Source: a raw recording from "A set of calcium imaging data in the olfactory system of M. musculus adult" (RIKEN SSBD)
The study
In vivo two-photon GCaMP imaging at several levels of the adult mouse olfactory system, comparing activity during nasal airflow and during odors at several dilutions. This is one recording of many, not chosen for what it shows, and may be uneventful.

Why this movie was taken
It is an amyl acetate 1:2000 trial (odor and dilution inferred from the file label) in olfactory bulb glomeruli, thought to show mitral/tufted cell dendrites. GCaMP variant is not recorded. Artificial sniffing, one cycle per 0.6 s, is inferred. Stimulus times are not recorded; onset near 43 s is inferred from sampled trials of this series, and the end is unknown. Both panels show the same 481 x 24 µm strip (0.66 µm per pixel, enlarged 3x). Top: gray fluorescence, fixed contrast, lightly smoothed. Bottom: dF/F against the 36-41 s mean, 4 µm blur, detector offset not subtracted; black no change, red +30%, yellow +80%, white +150% or more, blue -25%, cyan -50%. 256 frames, 0.109 s apart, each the mean of 3 scans, cover 36.0-63.9 s of a 70 s recording. No motion or bleaching correction, so shifts or drift can mimic signal.

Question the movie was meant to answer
Does fluorescence in the strip change around the odor period, and if so where, when and in which direction?

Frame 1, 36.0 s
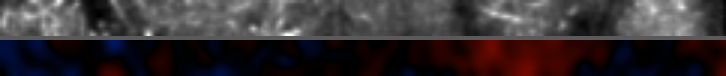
Mitral and tufted cells, the output neurons of the olfactory bulb, sit near their mean calcium level here except in one patch of neuropil that is modestly raised before the inferred odor onset. The strip crosses several patches of dendritic neuropil, probably glomeruli, where bright strands look like tuft branches; the dark gaps between them are probably unlabelled periglomerular cells or vessels. In each glomerulus, sensory axons sharing one odorant receptor release glutamate onto these tufts, while local interneurons limit the excitation. Calcium entering the depolarised dendrites brightens GCaMP, so the signal reports glomerular output cell activity, smoothed by the indicator's kinetics.

Many olfactory sensory neurons also respond to airflow; in other work airflow drove sensory axons in about half of glomeruli (PMC13116878). Each artificial sniff may therefore drive some glomeruli without odor. The trial asks whether dilute amyl acetate adds to, or suppresses, that airflow-paced activity.

At 36.0 s, calcium is about 10% above the baseline mean, up to about 14% in places, in the glomerulus with long bright processes, next to the bright one near the strip's end, and the rise spills over its dark borders. Its neighbours show only weak, patchy deviations of both signs, probably noise. The raised patch could be one phase of a sniff-locked rhythm, a spontaneous burst, or a slow decline across the baseline; a single frame cannot separate these.

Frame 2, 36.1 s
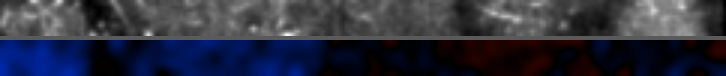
Calcium signal falls together in two glomeruli within about 0.1 s, still well before the inferred odor onset. Mitral and tufted dendrites in the end glomerulus, near baseline a frame ago, now read about 12% below it, and those in the broad neuropil beside it about 7% below. The previously raised patch with the long processes loses most of its excess, while the middle neuropil and the bright glomerulus beyond the patch barely change.

If this is neural, it would probably be the trough between sniffs: sensory input lapses, interneuron inhibition may help, and dendrites clear calcium. Many GCaMP variants decay over several hundred milliseconds, so so broad a one-frame fall could also include slight axial brain movement. The strands stay in place to well under a micrometre, which excludes a large sideways shift, and a focus change would have to spare the middle neuropil and the dark gap. The patch's quick fading makes a purely slow decline less likely; recurrence near every 0.6 s would favour sniff locking, though movement could share that rhythm.

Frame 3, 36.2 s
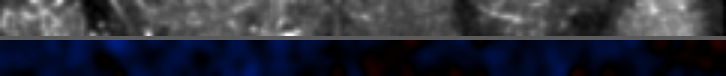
Mitral and tufted dendrites along the strip return toward a common resting level, still before the inferred odor onset. In the end glomerulus, signal recovers from about 12% below baseline to about 4% below it, and the neighbouring broad neuropil recovers partly, from about 7% to 4% below. The glomerulus with long processes moves the other way, losing its remaining excess and dipping slightly below baseline.

That patch has now fallen across three successive frames, consistent with dendrites clearing calcium after a brief burst or sniff-driven input. The end glomerulus was lowest for a single frame, which is what a 0.6 s cycle sampled every 0.1 s would show at its trough, so the sniff-trough reading remains open and renewed sensory input may already be lifting calcium. Opposite changes in different glomeruli argue against a uniform brightness shift, but slight tilt or focus change could still produce them. No glomerulus is clearly activated now.

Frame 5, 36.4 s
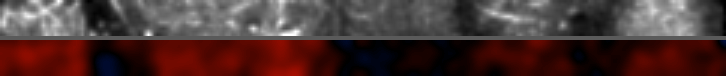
Mitral and tufted dendrites in several glomeruli take up calcium together, well before the inferred odor onset, so airflow or spontaneous activity is the likelier drive. The glomerulus with branching tufts at the strip's end and the broad neuropil beside it jump within about 0.1 s from slightly below baseline to roughly 10% above it, and climb to about 12-14% in the next sample. The patch with long processes is still low at that point and rises about one frame later; the bright glomerulus beyond it starts weakly, then strengthens to about 8%.

The rise follows glomerular borders: the dark gap stays within about 1% of baseline, and the dimmer middle neuropil barely changes. That, plus the staggered onset, favors synaptic input arriving at different sniff phases over a uniform brightness shift, though tilt or focus change remains possible. The recovery at 36.2 s continued straight into this rise, as expected for a trough followed by the next sniff. Sniff locking still needs repetition at about 0.6 s.

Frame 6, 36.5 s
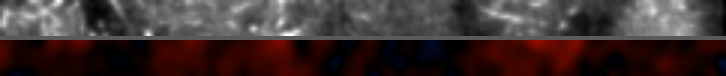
Mitral and tufted dendrites in different glomeruli are now at different phases of a calcium cycle, still well before the inferred odor onset. The glomerulus with branching tufts at the strip's end rose first and now falls first, from about 14% above baseline to about 4%. The broad neuropil beside it and the bright far glomerulus lose about half their rise, while the later-starting patch with long processes holds at its own peak of about 8%, higher in places. The middle neuropil stays near baseline.

This resembles 36.0 s, when the long-process patch was high and the end glomerulus near baseline; about 0.55 s has passed, close to one artificial sniff. This first apparent repeat favors airflow-paced input reaching glomeruli at different phases, probably shaped by differences in receptor sensitivity and local inhibition. One repeat is not proof, and brain movement at the same rhythm could contribute, although different phases in neighbouring glomeruli argue against a uniform brightness shift.

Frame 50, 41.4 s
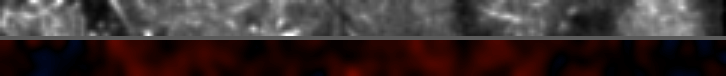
Mitral and tufted dendrites have kept the same rhythm for the past 5 s, before the inferred odor onset, with no sustained activation or suppression. Calcium in the end glomerulus swings by about 12% either side of baseline, in the broad neuropil by about 8%, in the long-process patch by about 6%, and in the middle neuropil by under 2%. In the cycle ending at 41.4 s, the end glomerulus and the broad neuropil reach their low near 40.9 s, jump to roughly 7-10% above baseline by 41.1 s, and are falling again by 41.4 s. The long-process patch lags by about 0.14 s: it is lowest around 41.0 s and only now rises. The far bright glomerulus changes little this time.

The same order occurred near 36 s, and the two end-glomerulus lows lie about 4.8 s apart, eight 0.6 s sniffs. This strengthens the case for airflow-paced input reaching glomeruli with fixed delays, probably set by receptor sensitivity and local inhibition. A thin oblique process beside the dark gap also pulses every sniff, peaking about 0.06 s after the end glomerulus, so it probably carries sniff-driven calcium too. The tissue shifts sideways by less than 0.1 µm, so only axial movement remains as a possible contributor. Any odor effect must stand out against this rhythm.

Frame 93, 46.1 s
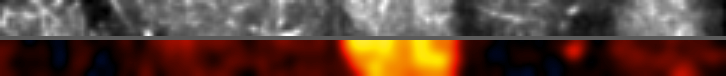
Mitral and tufted dendrites in one glomerulus, the middle neuropil that barely followed the airflow rhythm, are now strongly excited. Its calcium left baseline at about 43.1-43.2 s, climbed to about 90% above it by 44.5 s, and ranges from about 65 to 92% in the latest sniff cycle. The timing suggests that amyl acetate activates sensory axons converging there, with repeated sniffs and slow indicator decay probably sustaining the signal. The rise stops at sharp glomerular borders and far exceeds the earlier flicker, so movement cannot readily explain it. Two stronger zones probably reflect uneven packing or recruitment of tufts.

The far bright glomerulus responded slightly earlier and only transiently: it rose at 43.0 s, peaked at 15-19% by 43.7 s and has declined since. A small spot beside the far dark gap joined in at about 43.2 s, possibly a tufted dendrite or cell body; it pulses each sniff, lately between about 6 and 30%. The airflow-driven glomeruli instead nearly missed their 43.0 s pulse, perhaps from early inhibition or a brief flow change.

Sniffing continues: the middle glomerulus peaks near 45.7 s as the end glomerulus reaches its low, about 16% below baseline, and the broad neuropil about 5% below. Since 43 s the end glomerulus has peaked at only 4-7%, down from 10-14%, a mild reduction that could be lateral inhibition or weaker airflow drive.

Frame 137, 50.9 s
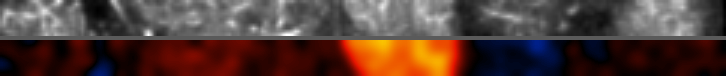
Mitral and tufted dendrites in the middle glomerulus are still strongly excited nearly 5 s later, and each sniff apparently renews the drive. Within the latest cycle their calcium climbs from about 50% above baseline near 50.3 s to about 80% at 50.6 s, then falls back to about 50% by 50.9 s. Slow indicator decay alone cannot produce that re-rise, so odor is probably still reaching the sensory axons. At a matched sniff phase the signal is about a fifth lower than at 46.1 s, perhaps from receptor adaptation, local inhibition or bleaching.

The peak again coincides with the end glomerulus's low, about 14% below baseline, so this phase relation repeats. The end glomerulus has kept its lowered peaks, mostly 3-8% above baseline against 10-14% before odor, so its mild reduction has lasted through every cycle since. The long-process patch dips later, to about 9% below baseline, and barely exceeds baseline in this cycle, unlike its earlier 8-10% highs. Lateral inhibition or weaker airflow drive could do this; for the patch, one cycle does not establish suppression. The small spot beside the far dark gap is down to about 10% or less, so its response has faded over several seconds, as has the far bright glomerulus's.

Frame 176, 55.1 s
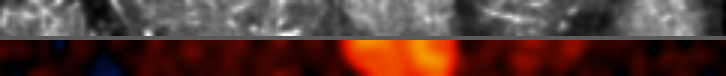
Mitral and tufted dendrites in the middle glomerulus are still driven sniff by sniff about 12 s after the inferred odor onset, but more weakly. In the latest cycle their calcium climbs from about 40% above baseline at 54.6 s to about 62% at 54.8 s, then falls to about 44% by 55.1 s. Both trough and peak are lower than near 50.5 s. Because this glomerulus barely pulsed before odor, the repeated rise suggests amyl acetate is still reaching its sensory axons, though lingering odor could suffice. Receptor adaptation, local inhibition or falling odor concentration could explain the decline. Bleaching probably contributes little, since its neighbours still rise above baseline.

The end glomerulus and broad neuropil reach their low at the middle glomerulus's peak, then recover to about 11-12% above baseline by 55.0 s. For the end glomerulus that is its first full-sized peak since 43 s, after peaks of only 2-6% up to 54.4 s. The long-process patch dipped further, averaging about 7% below baseline near 51.6 s with peaks below zero, before returning to highs of 8-11% at 54.6-55.1 s. These slow dips and recoveries could reflect lateral inhibition that wanes or a change in airflow drive; neither is measured here.

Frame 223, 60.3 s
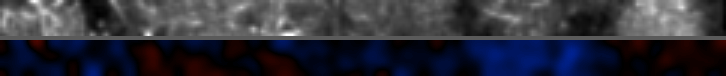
Mitral and tufted dendrites in the middle glomerulus have lost their odor-driven excitation and settled back to rest. Their last large sniff pulse reached about 64% above baseline at 55.4 s; the next was about 48% at 55.9 s, then calcium fell to about 20% by 56.4 s and under 10% by 57.0 s, with small, shrinking pulses, and met baseline near 58.5 s. The response had faded only modestly over the preceding 9 s, so this collapse within about 1 s suggests that amyl acetate was removed, more than continued adaptation, with indicator decay and residual odor perhaps shaping the tail. In the latest cycle it stays about 3-5% below baseline without a pulse; that slight undershoot could be residual inhibition, bleaching or drift.

Airflow-paced activity continues: the end glomerulus and broad neuropil are about 7-8% above baseline at 59.9 s, fall together to a low at 60.2 s, deepest in the end glomerulus at about 16% below, and recover to near baseline by 60.3 s. The end glomerulus mostly peaked at 8-12% after 55 s, close to its size before odor. This contrast argues that the odor input ended while sniffing persisted. The long-process patch lags as before but, after highs of 8-10% near 58-59 s, barely exceeds baseline now; one weak cycle does not establish suppression.

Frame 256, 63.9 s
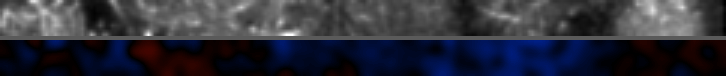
Mitral and tufted dendrites in the middle glomerulus remain at rest, about 3% below baseline throughout the latest sniff cycle, with no returning pulse. The odor response has therefore ended without visible rebound or late activation. The small deficit has outlasted the response by more than 3 s, so slow bleaching or drift now seems likelier than brief residual inhibition.

The airflow-paced rhythm continues. The end glomerulus and broad neuropil are about 7% above baseline at 63.5 s, reach their low at 63.8 s, and recover to near baseline by 63.9 s; the end glomerulus falls first and deepest, to about 16% below, the broad neuropil to about 10%. This low follows the one at 60.2 s by 3.6 s, or six 0.6 s sniffs, supporting sniff pacing. The long-process patch still lags, but its high is only about 5%; weaker airflow drive, inhibition or drift could explain this. Overall, the dominant odor-period effect was local, sniff-modulated excitation of one glomerulus, joined by a weaker transient rise in the far bright glomerulus and a mild reduction in the end glomerulus.

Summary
In each glomerulus, sensory axons sharing one odorant receptor excite mitral and tufted dendrites, and local interneurons probably limit that excitation. GCaMP reports the resulting dendritic calcium. From 36 s, several glomeruli rose and fell every 0.6 s by about 12% (end glomerulus), 8% (broad neuropil) and 6% (long-process patch, about 0.14 s later) either side of baseline; airflow-paced input is the likely drive. Sideways movement stayed below 0.1 µm, so only axial movement could contribute. The middle glomerulus barely joined in.

Calcium in the middle glomerulus left baseline at about 43.1-43.2 s, reached about 90% above it by 44.5 s, and was still 40-65% above at 55 s, with sniff-paced pulses. It weakened gradually, through adaptation, inhibition or falling odor concentration. After 55.9 s it fell from about 48% to under 10% by 57.0 s and met baseline near 58.5 s, most simply because odor input ended, with transmitter clearance and indicator decay shaping the tail. It then sat about 3-4% below baseline to 63.9 s while its neighbours kept cycling, which favours drift or bleaching over local inhibition.

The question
Yes. The clear change is a rise in one glomerulus, the middle neuropil, from about 43.1 s to 58.5 s: near baseline at 36.0, 36.4 and 41.4 s, 65-92% above around 46 s, about 44% above at 55.1 s, and slightly below baseline at 60.3 and 63.9 s. The sharp border and large size exclude movement as the main cause. Two weaker changes accompany it. The far bright glomerulus rises first, at 43.0 s, to 15-19%, and fades over several seconds. The end glomerulus shifts down by about 4-5% from 43 to 54.5 s, its sniff peaks falling from 10-14% to mostly 3-7%, and recovers at 55.0 s.

A companion trial of the same field, with increased airflow, argues against airflow as the cause of the rises: there the broad neuropil gains most (peaks near 48%) and the middle glomerulus only about 27% briefly, while here the broad neuropil shows no comparable rise. Attributing the changes to amyl acetate still rests on inferred timing and one trial without a blank.

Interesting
1. Glomeruli keep different sniff phases: the end glomerulus falls before the long-process patch, and reaches its low as the odor-driven glomerulus peaks. This could reflect receptor-specific latency or lateral inhibition. Fairly sure of the pattern, unsure of the cause. Test by changing sniff rate, blocking GABA receptors, and tracking axial motion with a calcium-independent red label.

2. The glomeruli sort differently by stimulus. The middle one responds strongly to odor and weakly to airflow, the broad neuropil the reverse, and the end glomerulus follows airflow but dips during odor. Receptor differences could explain the sorting. The dip could be lateral inhibition, known elsewhere to be generally sparse (PMC6367436), or reduced airflow drive; a nearly missed pulse in the airflow-driven glomeruli at 43.0 s hints that flow may change at odor onset. Fairly sure of the pattern in these two trials. Test with flow recording, blank trials, and imaging of sensory axons.

3. Sniff pulses in the middle glomerulus grow as its mean falls: trough-to-peak swing rises from about 15% just after onset to 30% by 48-51 s, then eases to about 24% by 54-55 s. Sustained excitation may give way to phasic drive, or less indicator saturation may expose the pulses. Moderate confidence in the growth, low in the cause. Test across repeats and dilutions, with a faster indicator or glutamate sensor.

